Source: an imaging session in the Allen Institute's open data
# Two sets of cells fill the gap left by a missing image, one at rest and one on the run

When an image dropped out of a steady series of flashes, the visual cortex of this mouse did not fall silent. Some excitatory cells became active in the blank, and which ones did so depended on what the animal was doing. At rest there was a slow, widespread swell of activity, clearest in about seventy scattered cells. During running that swell vanished, and a dozen other cells fired early and hard.

Running also exposed a difference between cells only 100 µm apart in depth. In the deeper cells it amplified the existing responses to images. In the upper cells it also changed which cells responded most.

## The circuit and the experiment

Primary visual cortex (V1) sends its output to a ring of higher visual areas, among them the lateromedial (LM), anterolateral (AL) and anteromedial (AM) areas. Excitatory cells in the upper layers carry much of this traffic. Their firing depends on the image, on local inhibitory cells, and on signals of movement and arousal.

The recording followed 803 excitatory cells in one adult male mouse, using the calcium indicator GCaMP6f imaged about 11 times a second. Of these, 487 "upper" cells lay 175 µm deep in all four areas. Another 316 "deeper" cells lay at 275–285 µm in LM, AL and AM, probably in lower layer 2/3 or near layer 4.

The mouse had been trained to lick when a repeated picture changed. On this day it only watched, with no spout and no reward. The eight photographs were fairly new to it, having appeared in two earlier sessions. For an hour, an image came on for 0.25 s every 0.75 s, with grey in between. The image changed 355 times and was omitted 204 times. Grey periods flanked the hour, and a short film ended the session.

The mouse alternated between spells of running and long rests. It ran through 28% of the flashes, typically at 32 cm/s and with a pupil 20% wider, and was still through 64%. It had not stopped noticing the screen: when running, it slowed by about 5 cm/s after a change or an omission, against 1 cm/s after an ordinary repeat.

About half of the cells (386) responded to at least one image, and 200 of those to only one. Deeper cells responded more often than upper cells, 65% against 37%, matching a gradient known from V1 (O'Herron and colleagues, 2020). The film drove another 188 cells that the photographs did not.

## At rest, a slow swell fills the blank

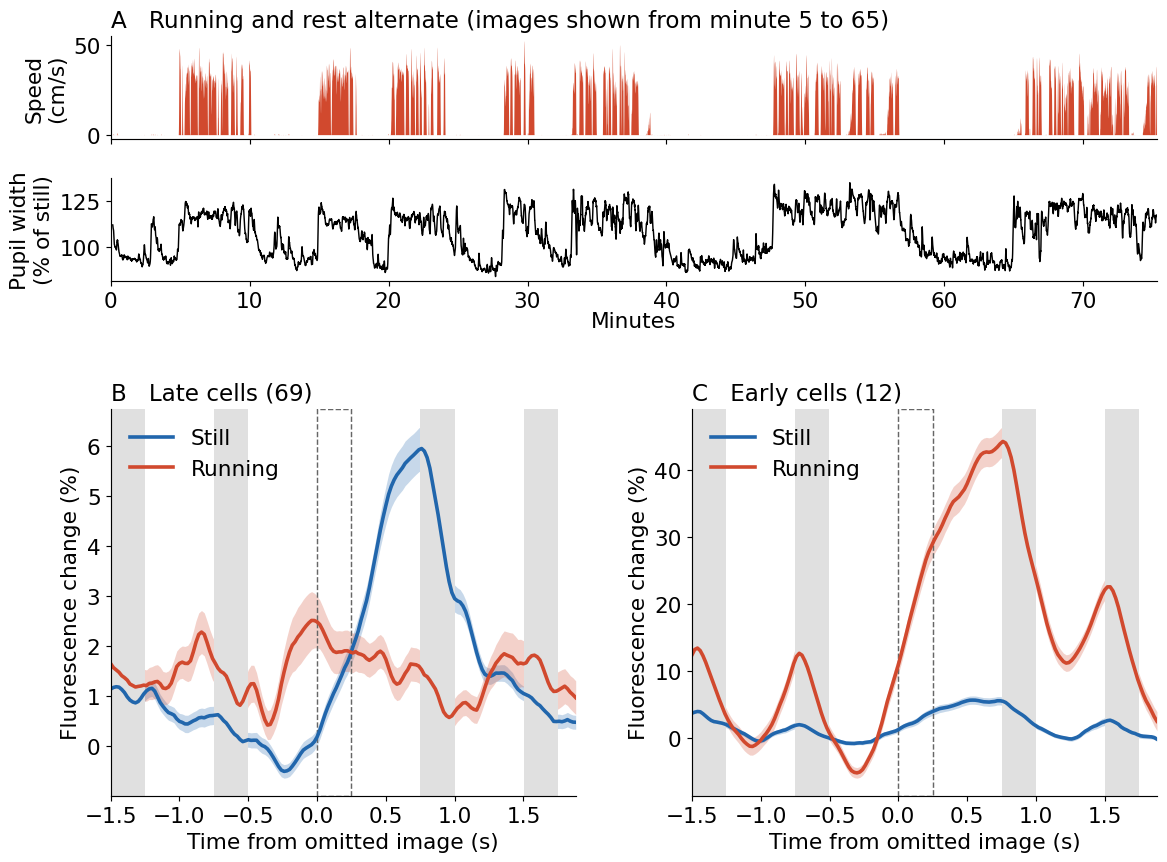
*A: running and pupil size across the session. B, C: mean activity of the two groups around an omitted image (dashed box). Grey bars mark images shown, and bands are standard errors. The vertical scales differ.*

Sixty-nine cells, 9% of the total, responded to omissions when the mouse was still but not when it ran. I call them late cells. They reached half their peak 0.35 s after the missing image was due and kept climbing until the next image cut them off. They made up 9% of cells in V1, 13% in LM and 8% in AL, but only 2 of the 134 cells in AM. Most of them, 50 of the 69, were not driven by any photograph.

The group has no sharp edge, and its size depends heavily on the measure used. It supplied a little under half of the extra bursts in the blank. The burst rate of the remaining cells rose too, by about 70% at rest, whereas during running it halved.

On omissions not used to pick the late cells, their fluorescence rose by 4.6% during stillness and by −0.1% during running. The swell was dependable in the group and rare in any one member. The group's activity rose on 87% of still omissions, yet the typical cell fired a detectable burst on only 7%. Different cells therefore carried it on different occasions. It held a faint trace of which picture was missing: a readout of the group named the image about 20% of the time, where guessing gives 12.5%. That picture was also the last one shown, so the trace need not be a prediction.

Arousal may explain a little of the dependence on state. The swell was 5.2% in stillness with a narrow pupil and 3.2% with a wide one, still well above its size during running, but it showed no steady trend with pupil size. The contrast with running held with horizontal gaze matched, and the swell was unrelated to brain motion. The surrounding mesh of axons and dendrites swelled too, but these fluorescence values are what remains after its contribution is removed.

The late cells did more than return to their resting level. Their activity in the blank was about three times what they showed on a prolonged grey screen. My guess is a rebound: each image inhibits them, and in a quiet cortex they overshoot as the inhibition wears off. The usual half-second gap would be too short to reveal this. During running the group shows a small bump at the end of ordinary gaps, but only about half its members rose more there than at rest, so a faster rebound is not established.

## During running, a dozen cells take over

Twelve cells, six in LM and six in AL, responded to omissions during running. The count cannot be compared with the 69, because running offered only 54 omissions against 135 at rest. These early cells behaved very differently. Their fluorescence rose by 41% during running, against 5% during stillness, again on omissions not used to pick them. The group responded on every running omission, and the average member fired a detectable burst on 46%. Seven of the twelve also responded weakly at rest.

Unlike the late cells, they were helped by arousal. Their response grew from 3% in stillness with a narrow pupil to 9% with a wide one, before the much larger step that came with running.

Their timing shows that the omission itself does not trigger them. They began to rise about 0.15 s before the image was due, and had completed a third of their climb before anything had gone missing. All twelve also climbed in the ordinary gaps between flashes, and each arriving image knocked them back down. Only one was excited by any photograph. An omission simply let the climb continue.

Other work supports this reading. In electrode recordings from the same task, cortical firing ramps through an omission without a break, and cells that are active between images are especially sensitive to running and pupil size (Nitzan and Buzsáki, 2025). Similar ramps appear in untrained mice and look like relaxation from the last stimulus rather than prediction of the next (Huang and colleagues, 2026). The electrode study found much the same dynamics at high and low running speeds, but its mice averaged about 40 cm/s. The long rests of this mouse may be why a second group stands out here.

The early cells resemble VIP interneurons, which promote excitatory firing by inhibiting other inhibitory cells. VIP cells are active during running, prefer weak stimuli (Millman and colleagues, 2020), and ramp through omissions of familiar images (Garrett and colleagues, 2020). The early cells might be the excitatory cells most strongly released by that circuit. This is a guess, since no interneurons were recorded, and the VIP ramp is mainly a feature of well-known images rather than new ones.

## The resting swell doubles within the hour

The late cells' response was not fixed. Across successive 20-minute periods it grew from 2.6% to 4.7% to 6.0%. During running it stayed near zero throughout. Pupil size, gaze and the time since the mouse last ran did not account for the growth, and the noise in these cells was unchanged.

Nor was the whole cortex becoming more excitable. The image responses of deeper cells stayed within about 10% of their starting size, and those of upper cells fell by a fifth at rest. The early cells' omission response, if anything, fell too, from 45% in the first period to 32% in the last.

One possibility is that thousands of repetitions strengthen the inhibition that each image recruits, and with it the rebound. That would fit a stage at which the images are passing from new to familiar. A slow change of state that the pupil does not reveal could do the same, and one session cannot separate the two.

## Running amplifies deeper cells and reshuffles upper cells

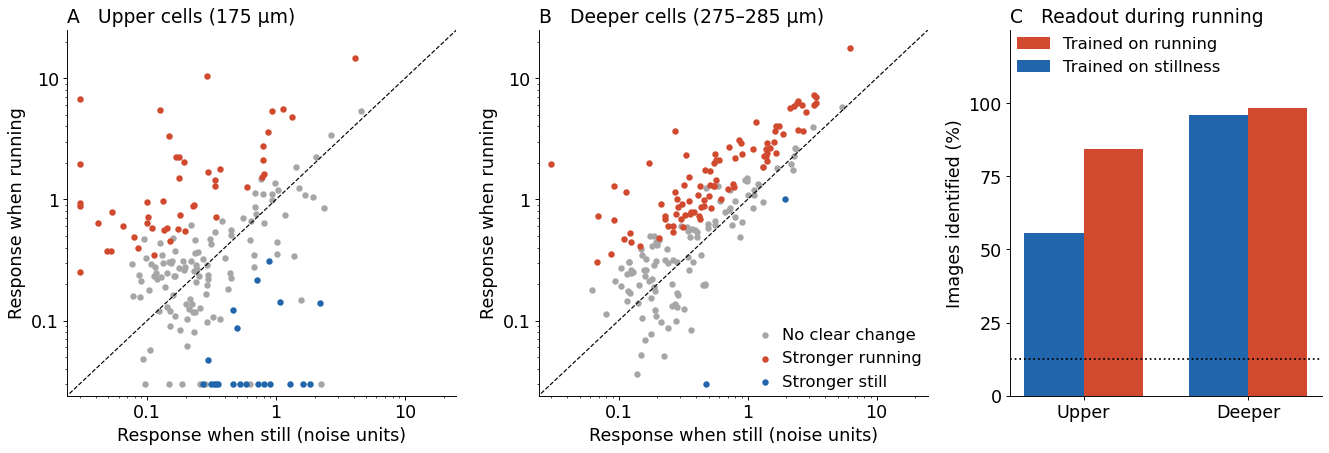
*A, B: each dot is one cell's response to its best image, in multiples of its own noise. Responses near or below zero sit along the edges. C: how often a readout identifies the image during running. The dotted line is chance.*

Among the 204 image-driven deeper cells, running acted much like a volume control. It multiplied the typical response by 1.7, with 92 cells significantly stronger and only 2 weaker. Cells that responded best at rest also responded best during running, with a rank correlation of 0.78. The gain was just as large when running was compared with alert, wide-pupil stillness, so it was tied to movement more than to arousal.

The summed response of the 182 image-driven upper cells also grew 1.7-fold, but unevenly: 48 were strengthened and 21 weakened, many of the latter to nothing. A cell's best-image response at rest said little about that during running: the rank correlation was 0.10, against about 0.8 between separate sets of trials within a state. The reshuffling was strong in LM and AL and milder in V1. It was also partial. Across all cells and images, the resting and running patterns correlated at 0.56, against 0.85 in deeper cells.

Weak signals do not explain this. Among strongly responding cells, running changed the response more than fourfold in 39% of upper cells and 10% of deeper cells. Upper cells did not appear to slip out of focus, as their resting brightness typically shifted by less than 1%. Counting only clear bursts does narrow the contrast, to rank correlations of 0.45 and 0.78.

Running was not the only thing that reshuffled upper cells. Even at rest, their ranking correlated at only 0.2 between two directions of gaze, against 0.6 in deeper cells. Gaze drifted through the hour, so time may share the blame. With gaze matched, however, rest and running still correlated at only 0.2 in upper cells, against 0.7 below.

Running made single flashes easier to identify at both depths, raising accuracy from 85% to 98% in deeper cells and from 52% to 84% in upper cells. A readout that had learned the deeper cells' resting responses still scored 96% during running. The same transfer in upper cells scored 56%, though a readout that had learned from both states recovered most of the benefit. Transfer from running back to rest was costly at both depths, so even the deeper code was not wholly independent of state.

A plausible mechanism is that deeper cells are dominated by visual input, which running scales, while upper cells depend more on feedback and on local inhibition. In V1, running shifts the baseline activity of one major inhibitory class in opposite directions at different depths (Dipoppa and colleagues, 2018). That reversal lay near 300 µm, however, below both depths here, and in that study running's effect on excitatory visual responses did not vary with depth.

## In LM and AL, the deeper cells mark a change

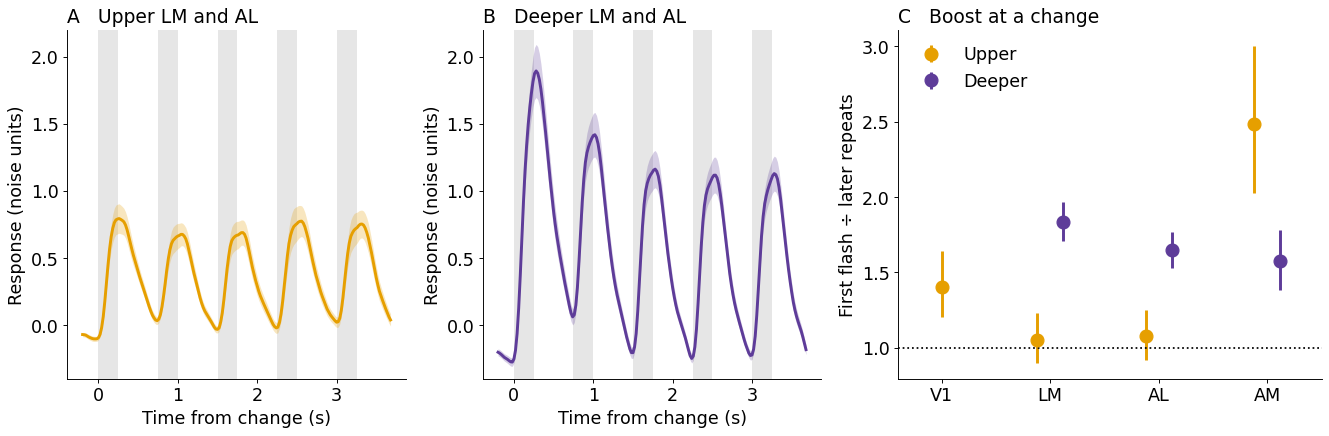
*A, B: mean response to a cell's best image over the first five flashes after it appears. C: the first response relative to the fifth and later flashes, with 95% intervals.*

Deeper cells responded most strongly when their image first replaced another. That first response was 1.8 times the later ones in LM, 1.65 times in AL and 1.6 times in AM. More than 80% of image-driven deeper cells leaned this way, and in LM and AL the extra response was essentially gone by the third flash.

The upper cells of LM and AL, lying just above them, had ratios of only 1.05 and 1.08. At rest they showed a small boost, about 1.25 against 1.8 below, and during running none. The split was present in both states, so it was not caused by the mouse slowing down.

This is not a general rule of depth. Upper V1 had a ratio of 1.4, and the 12 responsive cells of upper AM had the largest of all, 2.5.

The likely mechanism is adaptation specific to each image, for example in synapses that weaken with use and recover with rest. One skipped flash was enough to raise the deeper cells' next response by 30–40%, while upper LM and AL gained little or nothing. The change signal needed neither licking nor reward. It is puzzling that the upper cells inherited so little of it. Inhibition that adapts along with excitation could cancel it, but that is speculation.

## Cells keep their own timing, and areas overlap

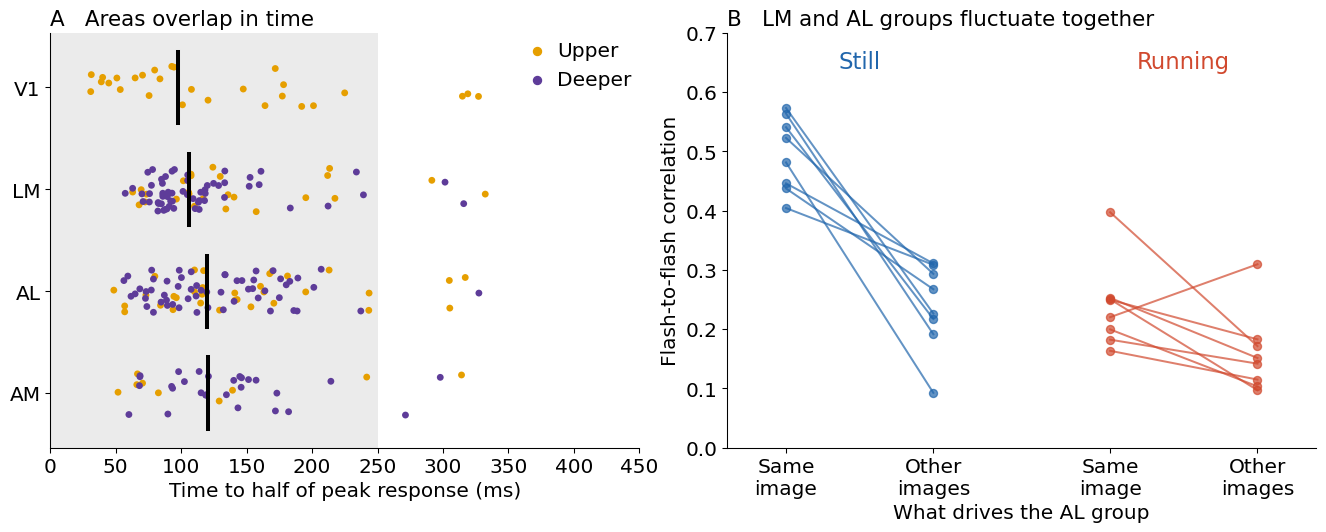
*A: when each cell reaches half its peak. Black lines are medians, and shading marks the image. B: correlation between an LM group driven by the current image and an AL group driven by the same or other images. Each line is one image.*

Among 240 clearly responding cells, the middle 80% reached half their peak between about 70 and 210 ms after image onset. A cell's place in this order was stable, correlating at 0.90 between separate sets of trials. Fourteen cells reached half their peak only after the image had gone, apparently responding to its disappearance.

The area medians were 98 ms in V1, 106 in LM, 120 in AL and 121 in AM. This is not evidence of a hierarchy: the differences were not statistically reliable, and V1's lead depended on which cells were counted. Many V1 cells were slower than the typical AM cell.

In cells active in both states, running shifted the median timing by less than 10 ms, even as it changed response size. Each cell's delay probably reflects its own inputs and how long it keeps firing. Calcium signals are slow and were sampled every 93 ms, so absolute times are uncertain by tens of milliseconds, and small delays between areas could be hidden.

## Cells driven by the same image fluctuate together across areas

Any two cells varied almost independently from flash to flash, with an average correlation near 0.01. Groups revealed more structure. At rest, when the 20 to 40 LM cells driven by an image responded more than usual, so did the AL cells driven by that image, with a correlation of 0.50. Equally large AL groups tuned to other images reached only 0.24. The advantage held for all eight images, after allowing for pupil size, gaze and slow drift.

Much of this fluctuation was widespread: the LM group tracked the mesh of axons and dendrites in V1 just as closely. With that background removed in all areas, same-image groups still correlated at about 0.2, and other groups near zero.

Running lowered the same-image correlation from 0.50 to 0.24. That drop was much smaller when only clear bursts were counted, from 0.32 to 0.29. Running may therefore mainly remove small, widespread fluctuations.

These groups did not look like self-sustaining assemblies. On the opening grey screen, cells in different areas that preferred the same image were hardly more correlated than other pairs, 0.012 against 0.011. A shared visual input whose strength varies from flash to flash is the simplest explanation.

## What this session adds

In this mouse, both the response to an image and the activity in its absence depended on behaviour in a way that no single gain factor describes. Deeper cells in LM and AL gave a fairly stable account of the picture, stronger during running and stronger after a change. The upper cells' account shifted with running and with gaze. Activity in the blanks switched from a weak, widespread swell to early, strong firing in a few cells.

These are observations from one animal, with one field of view per area and depth. Deeper fields were blurrier, with larger cell outlines that may take in neighbours' signals, and upper fields dimmed by about 14% over the hour. Both may contribute to the depth differences. A direct test of the rebound idea would be to vary the gap between images. Late cells should then keep time from the last image, whenever the next one is due.

